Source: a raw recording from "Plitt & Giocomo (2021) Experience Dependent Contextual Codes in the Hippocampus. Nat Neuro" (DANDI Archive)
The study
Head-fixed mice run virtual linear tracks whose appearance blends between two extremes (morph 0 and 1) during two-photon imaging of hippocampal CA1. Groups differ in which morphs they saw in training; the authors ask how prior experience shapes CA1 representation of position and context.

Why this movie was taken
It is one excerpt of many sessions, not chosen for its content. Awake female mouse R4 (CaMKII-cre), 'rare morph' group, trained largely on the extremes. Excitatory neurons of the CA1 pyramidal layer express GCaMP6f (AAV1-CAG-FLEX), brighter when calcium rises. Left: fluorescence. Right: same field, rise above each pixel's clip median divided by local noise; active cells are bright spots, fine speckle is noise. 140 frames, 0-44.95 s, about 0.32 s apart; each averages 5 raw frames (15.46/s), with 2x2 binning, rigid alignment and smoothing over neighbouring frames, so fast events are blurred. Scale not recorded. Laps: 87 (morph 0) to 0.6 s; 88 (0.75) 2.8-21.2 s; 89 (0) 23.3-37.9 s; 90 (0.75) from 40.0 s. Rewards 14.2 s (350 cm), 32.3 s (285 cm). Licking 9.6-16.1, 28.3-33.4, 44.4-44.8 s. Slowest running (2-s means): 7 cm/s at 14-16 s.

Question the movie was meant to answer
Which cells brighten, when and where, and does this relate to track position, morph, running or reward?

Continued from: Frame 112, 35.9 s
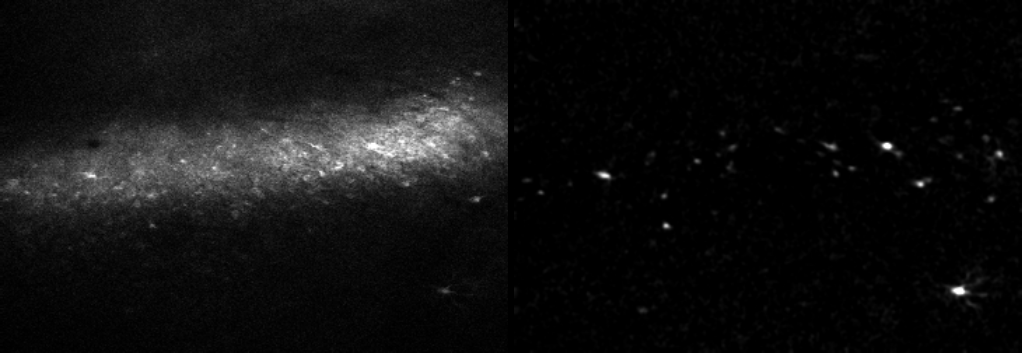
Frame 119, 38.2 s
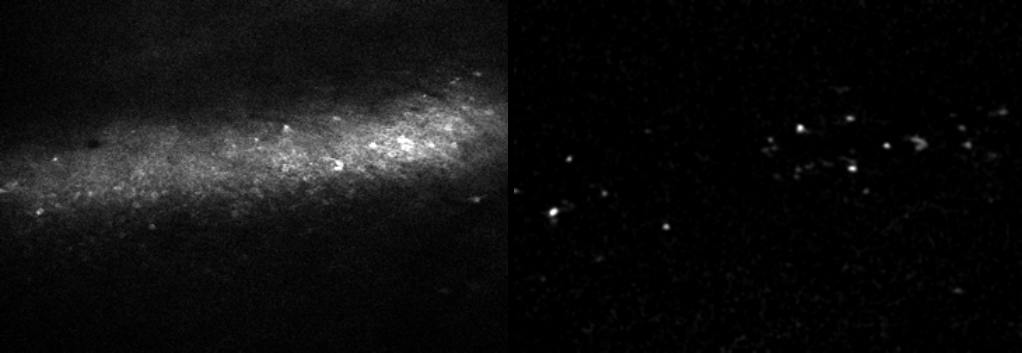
CA1 hands over to its end-of-lap set before lap 89 finishes at 37.9 s, as it did on lap 88, so leaving the track cannot have started the first replacements. The dim-end cell fades by 36.9 s, and a lower cell in the brightest stretch peaks at 36.5-36.9 s while its strong upper neighbour holds, then slowly dims. By 37.5 s an upper-edge mid-layer cell and a low dim-end cell are strong, and a small source below the layer has flashed briefly. Fields near the track's end fit this order.

This is the ensemble that closed lap 87, also at morph 0. The upper-edge mid-layer cell, the lower bright-stretch cell and the low dim-end cell occupy the same sites as then, and the patterns at 0.6 and 38.2 s correlate at almost 0.9. The end of lap 88, at morph 0.75, shared almost nothing with them. Because the match begins before the boundary, it favours a place code specific to the morph, as when CA1 place cells remap between environments in other work (PMC12229899). A curved source then emerges in the brightest stretch at 37.8-38.2 s.

The second multipolar cell falls silent: its processes are nearly gone by 36.5 s and its soma, halved within about a second of its peak, is faint by 38.2 s. The first cell took nearly twice as long, so it probably spiked for longer or at higher rates.

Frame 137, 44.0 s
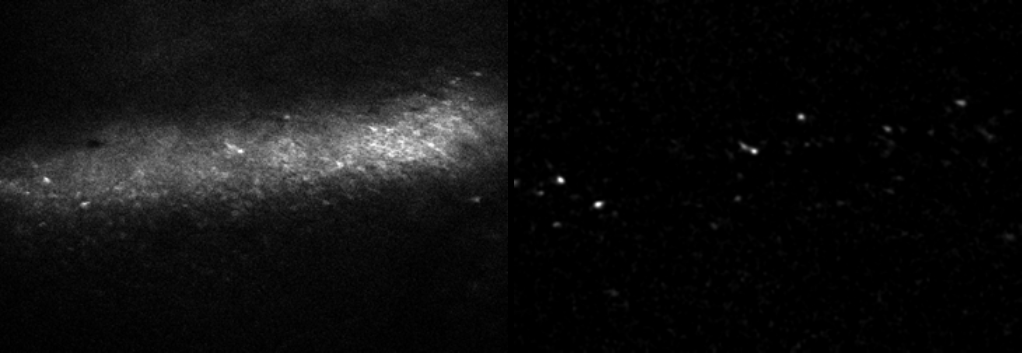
CA1 runs its gap set, then brings in a new sequence as lap 90 (morph 0.75) begins at 40.0 s. In the gap, the curved source in the brightest stretch strengthens by 39.1 s and outlasts its lower companion and the low dim-end cell, both gone by 40.1 s. These are the sites of the gap after lap 87, lighting in the same order, and the gap after lap 88 had none of them. Both matching gaps lie between a morph 0 and a morph 0.75 lap, so either neighbour could set the pattern.

By 41.1 s, a far dim-end cell and a lower-edge cell are strong while an elongated source lights at the upper edge. The first two are the cells that fired at about the same track position on lap 88, and they were silent early in lap 89. Reuse is partial: lap 88's tailed upper-edge cell does not return. With running at least as fast on all three starts, morph explains this better than speed.

A cell in the brightest stretch then peaks around 42.0 s. By 44.0 s, two dim-end cells, a tailed mid-layer cell and an upper-edge cell building since 42.0 s dominate, before licking starts at 44.4 s. The tailed cell sits where one fired at 9.4-10.7 s on lap 88.

Below the layer, diffuse sources appear at two different sites, at 40.1 and 42.0 s, both apart from the two multipolar somata, so several deep cells are involved.

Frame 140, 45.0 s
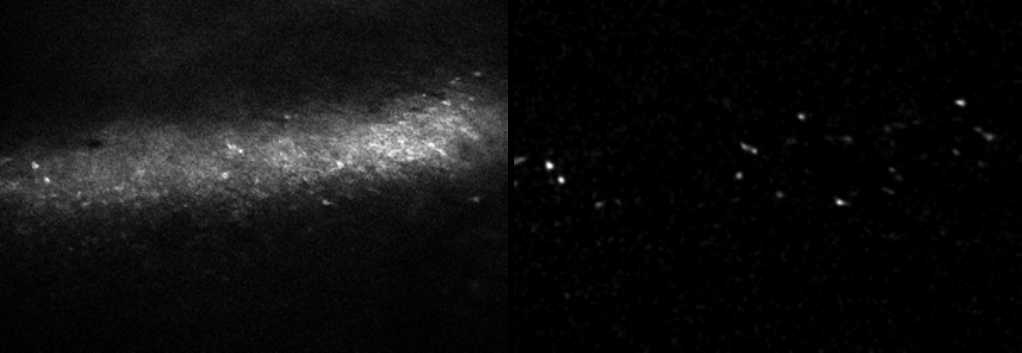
CA1 is still passing activity between cells as lap 90 (morph 0.75) and the clip end, and a brief licking bout brings no layer-wide burst. At the far bright end, an upper-edge cell, weak at 44.0 s, is strong by 44.3 s. A dim-end cell beside one already active is faint at 44.3 s and strong by 44.6 s, while a lower-edge cell under the brightest stretch and a compact mid-layer cell build over the same interval. Meanwhile the lower dim-end cell fades quickly and the tailed mid-layer cell dims gradually.

These rises begin before licking at 44.4 s, so licks probably did not start them, though frame smoothing blurs onsets; expectation remains possible. The dim-end cell is the one that rose near lick onset on lap 88. The compact mid-layer cell occupies a site active on laps 88 and 89 just beyond this point of the track, so it may hold a similar field at both morphs.

Across the clip, scattered, staggered activity favours place-like sequences over responses to licking or reward alone. The two morph 0.75 laps share part of their sequence at matched positions, the two morph 0 laps share their ending, and laps of different morph share almost nothing. CA1 thus appears to keep largely separate maps for these two morphs, with a few shared cells, though only two laps of each, one of them just its end, are seen.

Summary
CA1 pyramidal neurons keep a small, changing set of cells active. In other work, inputs from CA3 and entorhinal cortex drive bursts at particular places; GCaMP6f reports the calcium that enters, with a lag. Here scattered cells rise and fade in staggered order, mostly within one or two seconds, with no layer-wide burst.

Late in lap 87 (morph 0) about half a dozen cells are strong (0.0 s), and the gap replaces nearly all of them. Lap 88 (morph 0.75) recruits successive groups through the onset of licking (10.3 s) and the approach to reward. Recruitment slows after reward at 14.2 s, resumes from about 15.8 s, and brings late-lap sets (17.8 s) that retire before 21.2 s. The end of this lap and the next gap use different cells from those at 0-2.6 s. Lap 89 (morph 0) starts sparsely, recruits broadly before reward at 32.3 s, drops to a few cells (33.6 s) and rebuilds by 34.9 s. It then ends with the cells that ended lap 87, and the following gap repeats too (38-40 s). Lap 90 (morph 0.75) reuses part of lap 88's opening (41.1 s) and is still running at 45.0 s.

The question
Largely answered for place and morph, within few laps. The movie shows which cells brighten and when: small, changing groups spread along the layer (compare 0.0, 10.3, 17.8, 33.6 and 45.0 s). Position: patterns return in order on another lap, at 0-2.6 and 38-40 s and at 3.9 and 41.1 s. Morph: at matched positions the two morph 0.75 laps correlate at about 0.27 on average (up to about 0.7 early on), and morph 0 with 0.75 at about 0.0. The ends of laps 87 and 89 match, while lap 88's does not. Speeds at lap starts are similar and the field stays in one plane, so neither explains the difference. Three other mice in the dataset likewise show almost no overlap between opposite extremes, and in two mice laps at the same extreme do overlap. Licking and reward alone explain little: many rises precede them (9.4-9.7, 12.6-13.6, 31.4-31.7 s). Candidate exceptions are one far dim-end cell at 14.6 s and one of the mid-layer pair from 32.3 s, neither repeated at the other reward. Limits: two laps per morph, one seen only at its end; slow change over time, and running within the lap, are not excluded.

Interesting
1. Specific and shared cells. Most cells fire at one morph, but a mid-layer site is active near 250-335 cm on laps 88, 89 and 90 (11.3, 33.6, 45.0 s), while a dim-end cell returns only on the morph 0.75 laps (10.3-11.3, 45.0 s). The first may hold a shared field, the second a context-specific one or an approach signal. Same cells: likely; meaning: uncertain. Track both footprints over many laps, aligned separately to position and first lick, at each morph.

2. Post-reward lull. Few cells are recruited for one to two seconds after both rewards. Slower progress through fields, or a changed network state during consumption, could cause this. The lull is moderately certain, its cause unknown. Compare speed-matched unrewarded passes and reward omissions, with local field potential recordings; these would also test the far dim-end cell at 14.6 s.

3. Deep multipolar cells. Below the layer, two different cells fill their somata and radiating processes, near 26.8-27.8 and 34.9-35.9 s, and processes dim before somata in both. The first soma decays about twice as slowly. They could be displaced pyramidal cells or off-target interneurons; neurons are likely, their type unclear. A z-stack and post hoc staining for CaMKII, GAD67 and GFAP would test this.

